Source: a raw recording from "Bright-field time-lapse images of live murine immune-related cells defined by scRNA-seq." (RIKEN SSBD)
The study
The depositors filmed single live mouse cells, then isolated each with an automated cell picker and assigned its type by single-cell RNA sequencing. One set covers three cell lines (T cell, leukemia, hematopoietic progenitor), the other primary blood CD4+ T, CD8+ T and B cells.

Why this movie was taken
It is one of many recordings in a collection pairing label-free movies with sequencing-defined cell types, and was not chosen for any event. This cell was typed as the leukemia line; the three lines were apparently imaged as a mixture (inferred from the file name). No treatment, stimulus or control is recorded; medium, temperature and substrate are unknown. Nikon Ti2-E, 20x, transmitted light, one focal plane; grey level is optical contrast and depends on focus, not a reporter. 30 frames, 1 min apart, 0 to 29 min. The single panel is a 32 x 32 µm crop, enlarged 4x (0.08 µm per pixel as shown; original 0.32), with fixed contrast and no frames dropped or averaged. The crop appears to be re-centred on the cell, so travel across the dish cannot be read from it.

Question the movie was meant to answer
What do the outline, size and internal texture of this cell look like over 29 min, and do they change?

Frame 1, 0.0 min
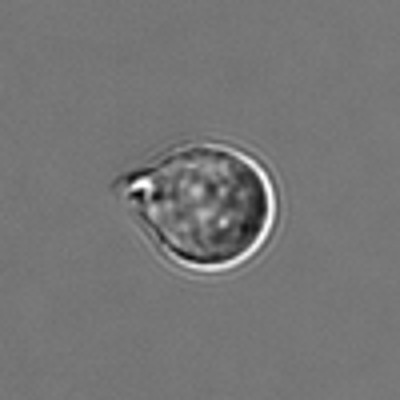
This is a single mouse leukemia-line cell, identified by sequencing after filming. In blood-lineage cells, a contractile actin-myosin cortex under the membrane rounds the cell against its internal pressure. Where the cortex is reorganised, the cell can push out a protrusion, bleb, or polarise into a front and a narrow rear, the uropod. A large nucleus usually fills most of such a cell, with organelles packed into the remaining cytoplasm. With no stimulus recorded, the movie probes baseline behaviour: whether outline, size and texture hold steady or are remodelled over half an hour.

The cell is now asymmetric. Its body is nearly round, about 10 µm across, with a smooth, unbroken edge that suggests an intact membrane under tension and shows no blebbing. One side tapers into a short, pointed extension, bringing the length to roughly 12 to 13 µm. A strongly refractile structure sits in this tip, possibly clustered granules or a membrane fold. The tip could be a uropod, an adhesion point or a remnant of a recent division; attached debris is also possible, and one frame cannot decide. The interior is finely mottled by organelles and perhaps chromatin, but no nuclear boundary can be resolved without a label.

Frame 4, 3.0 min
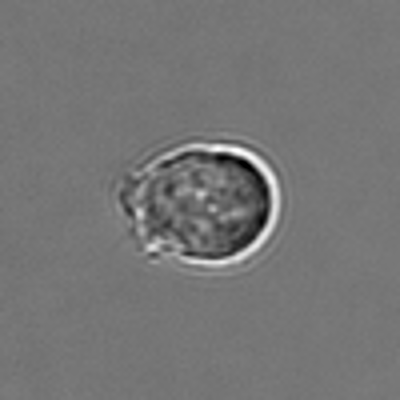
The cell is actively remodelling one pole, while the rest of its cortex stays smooth and rounded. By 1 min the pointed tip has given way to an irregular, fringed projection about 3 to 4 µm long. At 2 min a splayed, frilly protrusion of similar reach extends from a narrow neck. By 3 min this has shortened into a broad cap of small folds, and the body behind it is drawn out slightly, to about 12 to 13 by 10 µm.

This minute-scale turnover makes inert debris or a static division remnant unlikely. The folded, textured shapes fit actin-driven ruffles better than smooth, pressure-driven blebs; in other leukocytes, Arp2/3-branched actin pushes out such sheets and myosin helps retract them. The persistent one-sidedness indicates polarity, but with the crop re-centred, the active pole could be a front or a ruffling uropod. The internal mottling rearranges every minute, probably through organelle movement, though cell rotation or focus could contribute.

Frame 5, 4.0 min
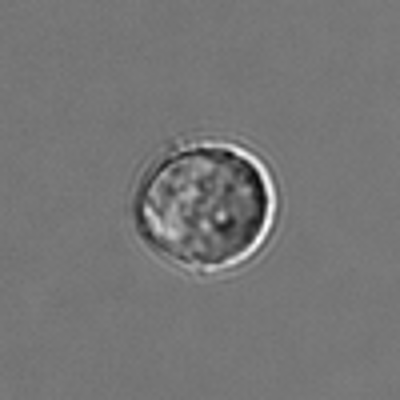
The cell has withdrawn its ruffles and rounded up within one minute. The frilly folds are gone, and length has fallen from about 12.5 to 11 µm while width has risen slightly to just over 10 µm. This fits actin disassembly in the folds together with cortical myosin pulling the membrane back in, with the drawn-out body relaxing toward a sphere.

The pole has not become identical to the rest of the cortex. It is now a smooth, broad cap that lacks the bright refractile rim seen around the other side, with a small irregularity where each edge of the cap meets that rim, and a bright band lies just inside it. The cap may be a thinner, spread-out margin or a low, pressure-driven bulge, with the band a folded-in remnant of the ruffles. Alternatively, the cell has rolled and carried the protrusion out of the focal plane, so full retraction is not proven. Inside, a compact bright spot beside a dark one now stands out, possibly a vesicle or granule.

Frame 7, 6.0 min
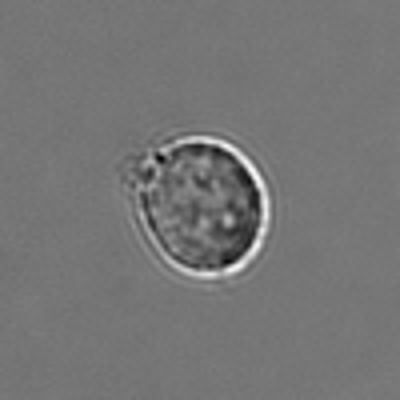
The cell is reshaping its surface again: the smooth cap of 4 min is lost and a frilly protrusion reappears. At 5 min the edge carries two different structures. One is a knob about 1 µm wide, near one of the irregularities that bordered the cap. The other, near the opposite border, is a smooth bulge about 3 µm wide with a faint rim. By 6 min the bulge has gone and its rim is bright and even, while at the knob's side a granular, fringed projection extends about 3 µm.

The smooth, short-lived bulge fits a bleb, where pressure pushes out weakened cortex until actin and myosin re-form beneath it. The fringe again fits actin-driven ruffling. Alternatively, a rolling cell brought both into and out of focus; the edge features shift the same way around the perimeter, which supports some rotation.

The fringe's quick return weakens my earlier reading of full withdrawal at 4 min. The body stays about 10–11 µm across and intact.

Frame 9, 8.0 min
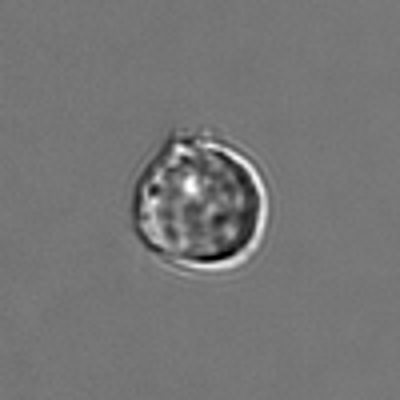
The cell again throws out a large, folded protrusion at its active pole, then flattens it into a broad cap within a minute. By 7 min the small fringe of 6 min has expanded into two lobes with a notch between them: a fold or ridge 3–4 µm long and a refractile knob with a thin fringe. The body behind them is drawn toward the knob. By 8 min both have collapsed into a cap that lacks the bright rim, ending in a small point at one border, and the body is back to about 10.5 µm across.

Local actin assembly could raise such folds, with myosin contraction and membrane tension flattening them. The cap recalls the one at 4 min, so ruffling and smoothing may alternate, though two instances cannot establish a rhythm. The opposite cortex stays smooth, supporting lasting polarity and weakening continuous rolling as the explanation, but a rocking cell could still hide folds out of focus. That caveat, and a probable focus change, also applies to the sharper granules and bright internal spot.

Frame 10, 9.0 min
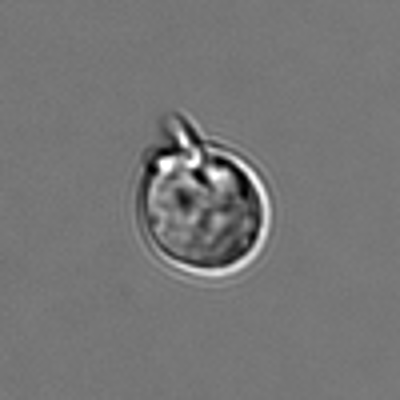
The cell raises a new protrusion at its active pole within a minute, probably by local actin assembly. The small point that bordered the cap at 8 min is replaced by a narrow, blade-like projection reaching about 3 µm beyond the body. A refractile line and dark streak continue from its base for about 2 µm across the body, so this looks more like a membrane fold seen nearly edge-on than a thin filopodium or a round, pressure-driven bleb. A dark-edged shoulder beside it may be a second, lower fold.

Two strongly refractile patches lie just inside the edge on either side of the blade's base, possibly folded membrane or organelles gathered there. The flank that lacked a bright rim at 8 min now has a thin, more even one, and the body remains about 10–10.5 µm across. This third smooth-to-folded change supports recurrent ruffling, still without a regular rhythm. Rocking could also have brought an existing fold into view: the bright internal spot of 8 min has disappeared and the deeper texture is softer, so the cell's orientation or focus probably changed too.

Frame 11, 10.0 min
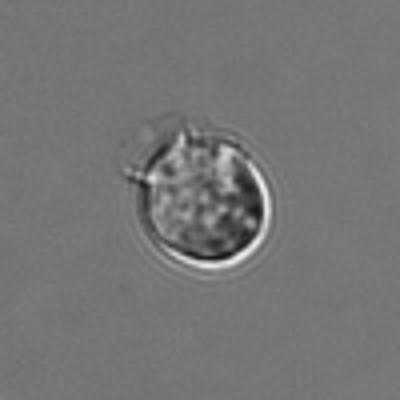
The cell has reshaped the active pole again, replacing the tall blade with a thin veil of membrane between two short projections. One projection, 1.5–2 µm long, lies where the dark-edged shoulder was at 9 min; the other, a peak of about 1 µm, lies near the former blade's base. Between them, a faint arc marks a very low-contrast veil reaching 2–3 µm beyond the body.

This fits an actin-supported sheet seen nearly face-on, with its edges or ribs seen more side-on. A young bleb filled with clear cytoplasm could look similar, but would not readily explain the flanking projections. The blade may have been partly retracted, or the same fold may have swung round and spread. The smooth caps at 4 and 8 min, also bordered by small irregularities, may therefore have hidden similarly thin sheets, so they need not mark full withdrawal.

The body remains about 10–11 µm across and intact. Its internal texture is more granular, through organelle movement, rotation or focus.

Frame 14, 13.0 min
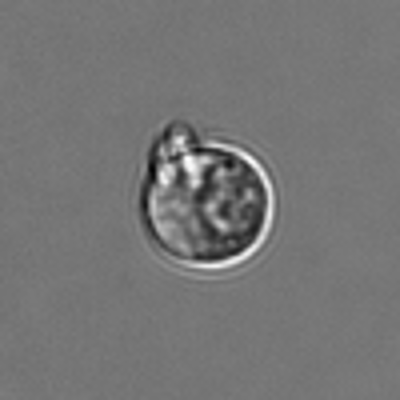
The cell retracts its thin veil, flattens the active pole, then pushes out a thicker, blunter protrusion. At 11 min the veil is gone, leaving a crumpled row of folds 1–2 µm high. By 12 min these have sunk into a low cap with two shallow swellings and bright patches just beneath. By 13 min a rounded knob about 3 µm wide projects 2–2.5 µm from that pole, with a lower shoulder beside it.

The knob's smooth outline fits pressure pushing cytoplasm outward, but its refractile contents make a freshly formed, clear bleb less likely. It may be an older bleb refilled with actin and organelles, a uropod-like bulge, or ruffles folded together; rocking could again alter the view. The body stays about 10 µm across and its opposite cortex smooth, so remodelling remains one-sided.

Inside, a dark arc now separates a smoother zone from a coarser one. It could be part of the nuclear edge, but a membrane fold or focus shift is equally possible.

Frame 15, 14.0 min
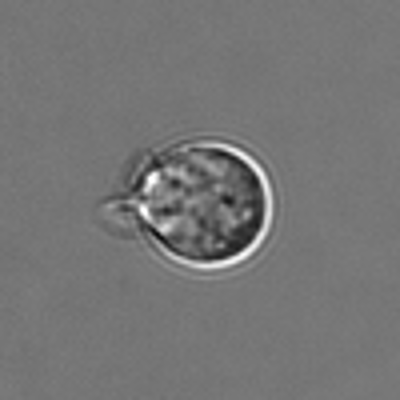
The cell replaces its blunt, refractile knob with thin membrane sheets within a minute, and its body is drawn out behind them. A very low-contrast, fan-like veil now reaches about 3–3.5 µm from a narrow neck, stiffened along one edge by a fold or rib. A second, fainter veil lies beside it, reaching 1–2 µm. Their thinness fits actin-driven lamellar ruffles, as at 10 min, better than a bleb. The knob may therefore have been ruffles folded together that have since opened out, though it could have retracted separately.

The body tapers toward the neck, with bright patches at the base of the sheets, suggesting local tension or cytoplasm drawn into that pole. The main protrusion lies roughly 60–70° around the perimeter from the knob, so either the protrusive site moved or the cell rotated. The internal dark arc has vanished, which fits a passing fold, orientation or focus effect better than a stably visible nuclear edge.

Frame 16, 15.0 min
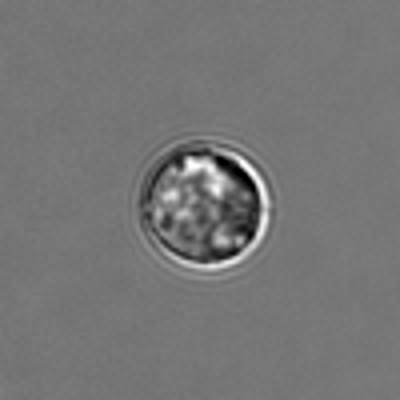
The cell has lost its protruding sheets from view and become almost circular within a minute. Overall length falls from about 14 µm to just over 10 µm, while the width stays near 10 µm. The neck and taper are gone, as expected if the actin in the sheets disassembled and cortical tension rounded the body. A volume change cannot be judged from one focal plane.

The active pole is still distinct. A smooth cap without the bright rim spans about a third of the perimeter, with a small irregularity at each border, as at 4 and 8 min. No veil is visible beyond it, so this third cap makes alternating extended and compact states more plausible, at irregular intervals.

Strongly refractile patches now lie beneath one border of the cap and deeper in the body, next to a dark crescent. They could be membrane folded back over the cell or regrouped organelles. Rolling that turned the sheets above or below the body, or a focus change, could also explain them, so complete retraction remains unproven.

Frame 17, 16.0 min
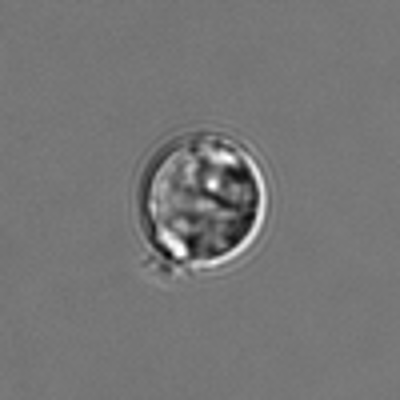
The cell begins to ruffle again at its active pole. A low, splayed fringe, reaching about 1–1.5 µm beyond the edge, emerges at one border of the smooth cap, while a smaller crumpled fold appears at the other. The body stays about 10–11 µm across and is not drawn out, so this is probably an early or weak round of actin assembly with little pull on the cell. The fine, irregular fringe fits ruffling better than a bleb.

The cap has widened from about a third to nearly half of the perimeter, mostly because the fringed border lies some 60° farther round while the other moved little. Simple in-plane rotation would shift both borders together; local remodelling or an out-of-plane tilt fits better.

A refractile bar about 2.5 µm long lies beneath the fringe, possibly membrane folded at its base or clustered organelles. Deeper inside, a compact bright spot beside a dark line lies within about 0.5 µm of a bright patch seen at 15 min. If it is the same organelle or fold, the cell hardly turned in plane, which again favours local remodelling of the cap. Most of the other patches of 15 min have changed, so a tilt or focus shift remains possible.

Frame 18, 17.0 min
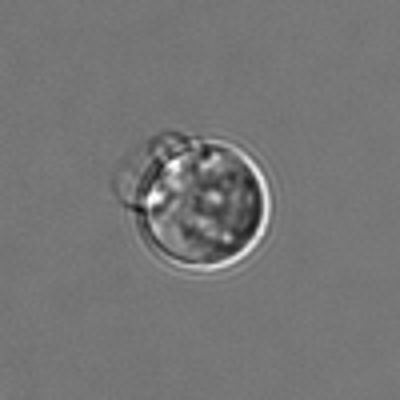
The cell strengthens its ruffling but concentrates it on a narrower stretch of cortex. The low fringe of 16 min has disappeared, leaving a smooth edge with a thin rim. About 60° around the perimeter, a very thin veil now reaches 2.5–3 µm beyond the body, edged by a dark fold or rib. On the other side of the active zone, the small crumpled fold has become a rounded, frilly lobe about 3 µm wide and 1.5 µm high.

The two protruding sites are closer together than before, so in-plane rotation alone cannot explain the change. Actin probably disassembled at the old fringe while new sheets assembled nearby, though tilting could have moved the fringe out of view. The arrangement recalls the veil of 10 min.

The bright bar has been replaced by patches beneath the two protrusions, possibly folded membrane or organelles at their bases. The body stays round, about 10 µm across, suggesting that these sheets pull on it little.

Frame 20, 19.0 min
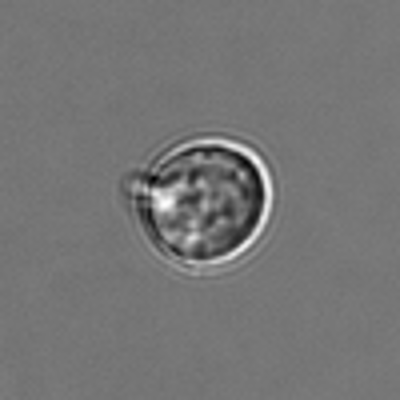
The cell retracts its ruffles to become nearly circular, then pushes out one compact protrusion at the same part of its active pole. By 18 min both the veil and the frilly lobe are gone, leaving a body about 10.5 µm across with a smooth, weakly rimmed cap. By 19 min a blunt, faintly fringed knob, about 2–2.5 µm wide and 1.5–2 µm long, rises close to where the veil had been. The lobe's former site stays smooth and has regained its bright rim, so protrusion has narrowed to one site.

Probably the actin in the sheets disassembled, then local assembly resumed where polarity cues persisted. The knob's textured contents fit folded ruffles better than a clear new bleb, though tilting could have hidden the sheets at 18 min.

A refractile patch lies beneath this site at all three times, perhaps organelles or folded membrane held there, which argues against much in-plane rotation. A second bright spot near the opposite cortex stands out only at 18 min, so organelle movement or a focus change is likely.

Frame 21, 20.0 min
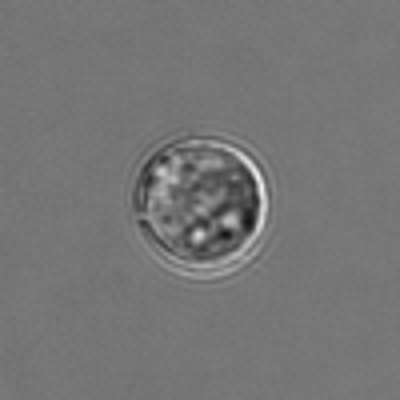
The cell takes in its compact knob within a minute and becomes almost circular again, about 10.5 µm across. This fits loss of actin support in the folds while cortical tension smooths the surface, although a tilt could have carried the knob out of focus.

The active pole remains as a smooth cap without the bright rim, now spanning roughly a third of the perimeter. A single small break interrupts its edge, about 30° around from the knob's former site. It lies near the middle of the cap rather than at a border like earlier irregularities, so it is probably a residual fold or pinched membrane, or the start of another ruffle.

The strong refractile patch beneath the knob has given way to weaker patches, fitting folded membrane that flattened or organelles that dispersed. It is therefore a less reliable landmark against rotation than I suggested at 19 min. Two bright spots with dark neighbours now stand out deeper inside, toward the opposite side, so vesicle movement, tilt or focus change remain possible.

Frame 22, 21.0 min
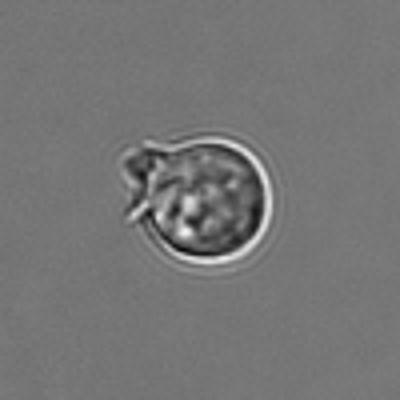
The cell breaks out of its rounded state again, raising a crown of folded membrane at its active pole within a minute, probably by renewed local actin assembly. Overall length grows from about 10.5 to 12 µm, with the folds reaching 2–2.5 µm beyond the body.

A straight, refractile projection about 2 µm long now rises close to the small break seen at 20 min, which therefore was more likely the start of a ruffle than a leftover fold. It could be a fold seen edge-on or a stiff, actin-bundled spike. Toward the opposite border of the former cap, a frilly lobe sits above a slight neck, where the body is drawn out. The textured, angular shapes fit ruffles better than a bleb.

The rest of the cortex is smooth and more evenly rimmed, so remodelling remains one-sided. Two bright spots still stand out inside, but both their positions and the rim contrast have changed, so a tilt or focus change may have contributed.

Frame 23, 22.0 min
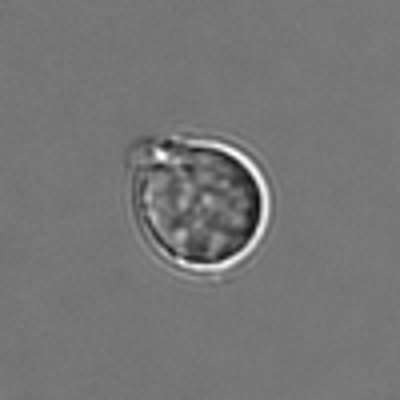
The cell partly dismantles its crown of folds within a minute and rounds up, but keeps a weak protrusion at one side of its active pole. The straight projection is gone, leaving a smooth, weakly rimmed margin where it stood. Its brief life argues against a long-lived, stiff actin bundle and fits a fold seen edge-on that has since flattened or tilted away.

Near the frilly lobe's former place, the cell now shows only a faint, low-contrast veil reaching about 1.5–2 µm, with a strongly refractile spot between dark patches at its base. The lobe probably thinned into a sheet as its folds collapsed, and the spot may be membrane bunched at the base or a clustered organelle. The neck has also gone, leaving a body about 10.5–11 µm across, as expected if local pull eased and cortical tension rounded it.

A small bright irregularity again marks the cap's far border. Deeper inside, the two bright spots of 21 min have faded to about half their contrast, but spots remain at those places to within about 0.5 µm and keep the same spacing. If they are the same pair of organelles, the focus or a slight tilt changed while the cell hardly turned in plane, so the loss of the straight projection was not a simple rotation.

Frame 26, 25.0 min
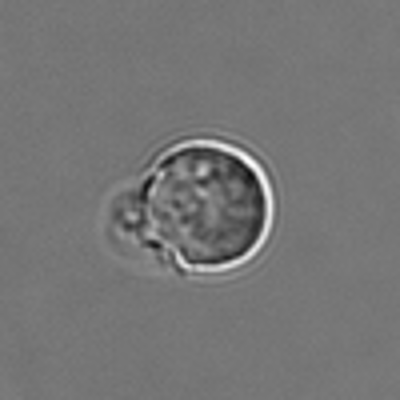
The cell shifts protrusive activity along its active pole and ends with a thin sheet around a refractile core. By 23 min the bright spot at the veil's base has gone, and the body tapers into a fringe with faint streaks reaching about 3 µm. By 24 min the taper has relaxed, and a crumpled band 1–2 µm high lines nearly 8 µm of margin, with short spikes at its far end. By 25 min a broad, faint veil reaches about 3 µm, enclosing a textured knob with a bright spot.

Renewed actin assembly probably spread the folds into a sheet. The knob could be a fold within it or an organelle drawn in; the smooth outline alone would also fit a bleb. The rim bends inward at the veil's border, perhaps where myosin pulls the cortex in.

The protrusive centre has moved some 50° around the perimeter, so the site drifted or the cell rotated. The opposite cortex stays smooth and the body about 10–10.5 µm across. Inside, the faded pair of bright spots stands out again at 23 min, within about 1 µm of where it lay, which gives no sign of rotation up to then. A broader spot lies near the body's centre at 24 min, and none remains there at 25 min, so organelles moved or focus and tilt varied.

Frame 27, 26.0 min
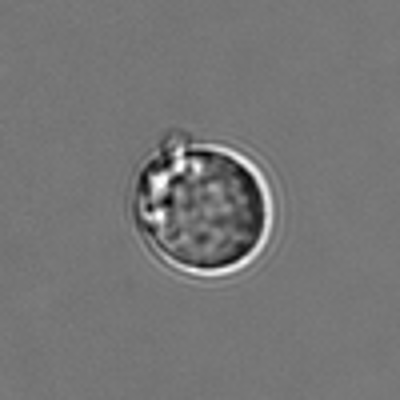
The cell takes its broad sheet out of profile within a minute and rounds up to about 10.5 µm across, leaving one small fringe about 2.5 µm wide and 1–1.5 µm high. The inward bend of the rim has gone too, as expected if local pull eased and cortical tension smoothed the surface.

A chain of very strong refractile patches, about 5 µm long, now lies just inside the smooth cap, running from the fringe's base past where the sheet was attached. This resembles 15 min but is more striking, and fits ruffles collapsed or folded back over the body better than complete disassembly. Tilt carrying the sheet above or below the body would look similar; ruffles closing into fluid-filled vesicles are possible, but no vesicle is seen forming.

The fringe lies some 70–75° around the perimeter from the sheet's centre. A nearby internal bright spot has moved under 1 µm; if it is the same structure, activity shifted without matching in-plane rotation.

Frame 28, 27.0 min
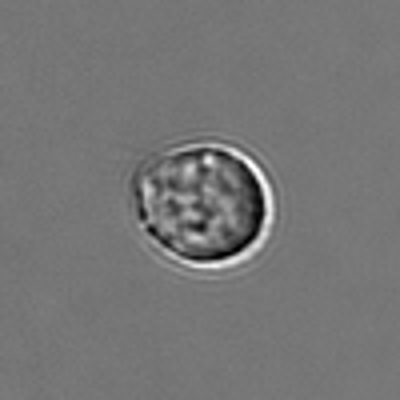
The cell clears the fringe and the strong refractile chain from its active pole within a minute, leaving a mostly smooth, blunt taper. The rim has returned where the fringe stood. The weakly rimmed cap has narrowed from roughly a third to about a fifth of the perimeter, with a small bright break at one border, as in earlier compact states. The pole is not quite bare: a very faint wisp reaches about 2.5–3 µm outward from the cap's other border, so a thin sheet or trailing fold probably persists out of focus.

The chain has given way to one weaker patch, about 2–2.5 µm long, just beneath the cap. Such rapid loss fits collapsed folds flattening back into the surface as their actin disassembled, and gives no support to longer-lived, fluid-filled vesicles. A tilt could also have hidden them, as the wisp suggests: two bright spots now stand out near the former fringe, and the mottling is coarser.

The body is slightly egg-shaped, about 11 by 10 µm, with flattened flanks beside the cap. Some cortical pull probably remains at this pole, although a tilted round cell with a low bulge could look similar.

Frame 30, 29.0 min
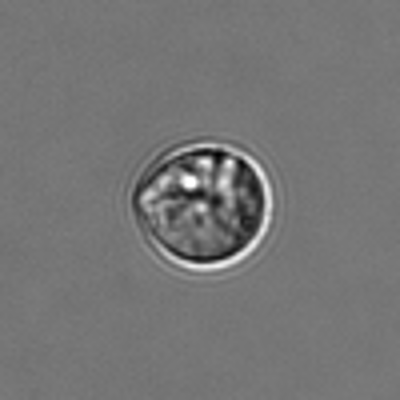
The cell keeps its outline compact while strong folds or clustered organelles appear across its body. At 28 min it is nearly round, about 10.5 µm across, with a small nub at the active pole and two very refractile bars just inside, linked to a band reaching another break in the rim. By 29 min the nub has given way to a smooth, blunt point, the rim is almost continuous, and several bright and dark streaks run inward from the margin around a compact bright spot.

The elongated shapes and link to the rim fit ruffles lying above or below the body better than scattered granules. The earlier compact states may therefore reflect ruffling out of profile as well as retraction; focus change could add to the contrast.

Over 29 min, the body stays about 10–11 µm across with no visible loss of integrity, while its one-sided protrusions and texture change from minute to minute. This fits a living, polarised cell, but does not establish migration or a response to a stimulus.

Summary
The cell probably balances two actin-based activities: a contractile cortex that keeps its body round, and local actin assembly that pushes out membrane sheets at one pole. Ruffling is inferred from shape, since neither actin nor myosin is labelled.

The body stayed about 10–11 µm across while that pole was remodelled almost every minute. The pointed tip at 0 min became frilly folds at 2–3 min, then a smooth cap at 4 min. Later protrusions included a blade (9 min), thin veils (10, 14, 17 and 25 min), a blunt knob (13 min) and a crown of folds (21 min). Between them the cell became compact, notably at 8, 15, 18, 20 and 27 min, ending at 29 min with a blunt point. The larger protrusions sometimes drew out the body behind them, which then relaxed.

Some compact states may hide folds rather than lack them: strong refractile patches lay inside the outline at 15 and 28 min, and a very faint wisp still left the pole at 27 min.

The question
The movie answers this mostly for outline, partly for size and texture. The outline clearly changes: mostly smooth and round, but with protrusions reaching 3–4 µm from one side (2, 9, 14 and 25 min) that shrink or leave the outline within a minute or two. Body diameter shows no trend, though small changes and volume cannot be judged from one plane. Internal texture is almost completely rearranged from one minute to the next, but organelle movement, overlying folds, tilt and focus cannot be separated. Nuclear shape and migration remain unanswered.

The behaviour is not peculiar to this cell. Three other leukemia-line cells in the collection also push out fringes and veils, whereas one T-line and one progenitor-line cell keep a smooth outline with an even rim. So few cells suggest, but cannot establish, a trait of the line.

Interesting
1. Protrusions stay on one broad side for 29 min although their exact site shifts. Two of the other leukemia cells ruffle mostly opposite a rounded, uropod-like knob; migrating leukocytes normally carry an actin-rich lamellipodium in front and a uropod behind (PMC2808253), so this pole is more likely a front than a ruffling rear. No knob is visible here, so confidence is moderate. Polarity without a stimulus is plausible: 10–38% of cultured human chronic lymphocytic leukaemia cells polarise spontaneously (PMC7010256). A leukemia cell on the same plate moved its ruffles all around its edge, so no constraint common to the plate fixes the direction, but flow or attachment near this cell could. The weak rim stayed on the same side even when the protrusion stood elsewhere (9, 13 and 26 min), so a local tilt of the light or the cell may add to it. Uncropped tracks, and labels for actin and a uropod marker, would decide.

2. Extended and compact states alternate irregularly, perhaps through competing actin assembly and contraction. I am moderately confident, because rocking could hide sheets and one-minute sampling could miss cycles. A pair of internal spots held its place from 21 to 22 min while one fold vanished, which favours local remodelling over in-plane rotation there. Fast three-dimensional imaging, with Arp2/3 or myosin inhibition, would test this.

3. Refractile patches under the pole come and go within minutes, but are not specific to retraction. They are strong as protrusions leave the outline (15 and 26 min), yet also while protrusions stand (9, 13, 16, 17 and 19 min), and weak in the compact cell at 4 and 20 min; overall they show no relation to how much protrudes. Folded membrane at the base of ruffles, or gathered organelles, fits better than folds collapsing each time, with low confidence. A membrane dye plus fluorescent dextran would distinguish surface folds from sealed, fluid-filled macropinosomes.

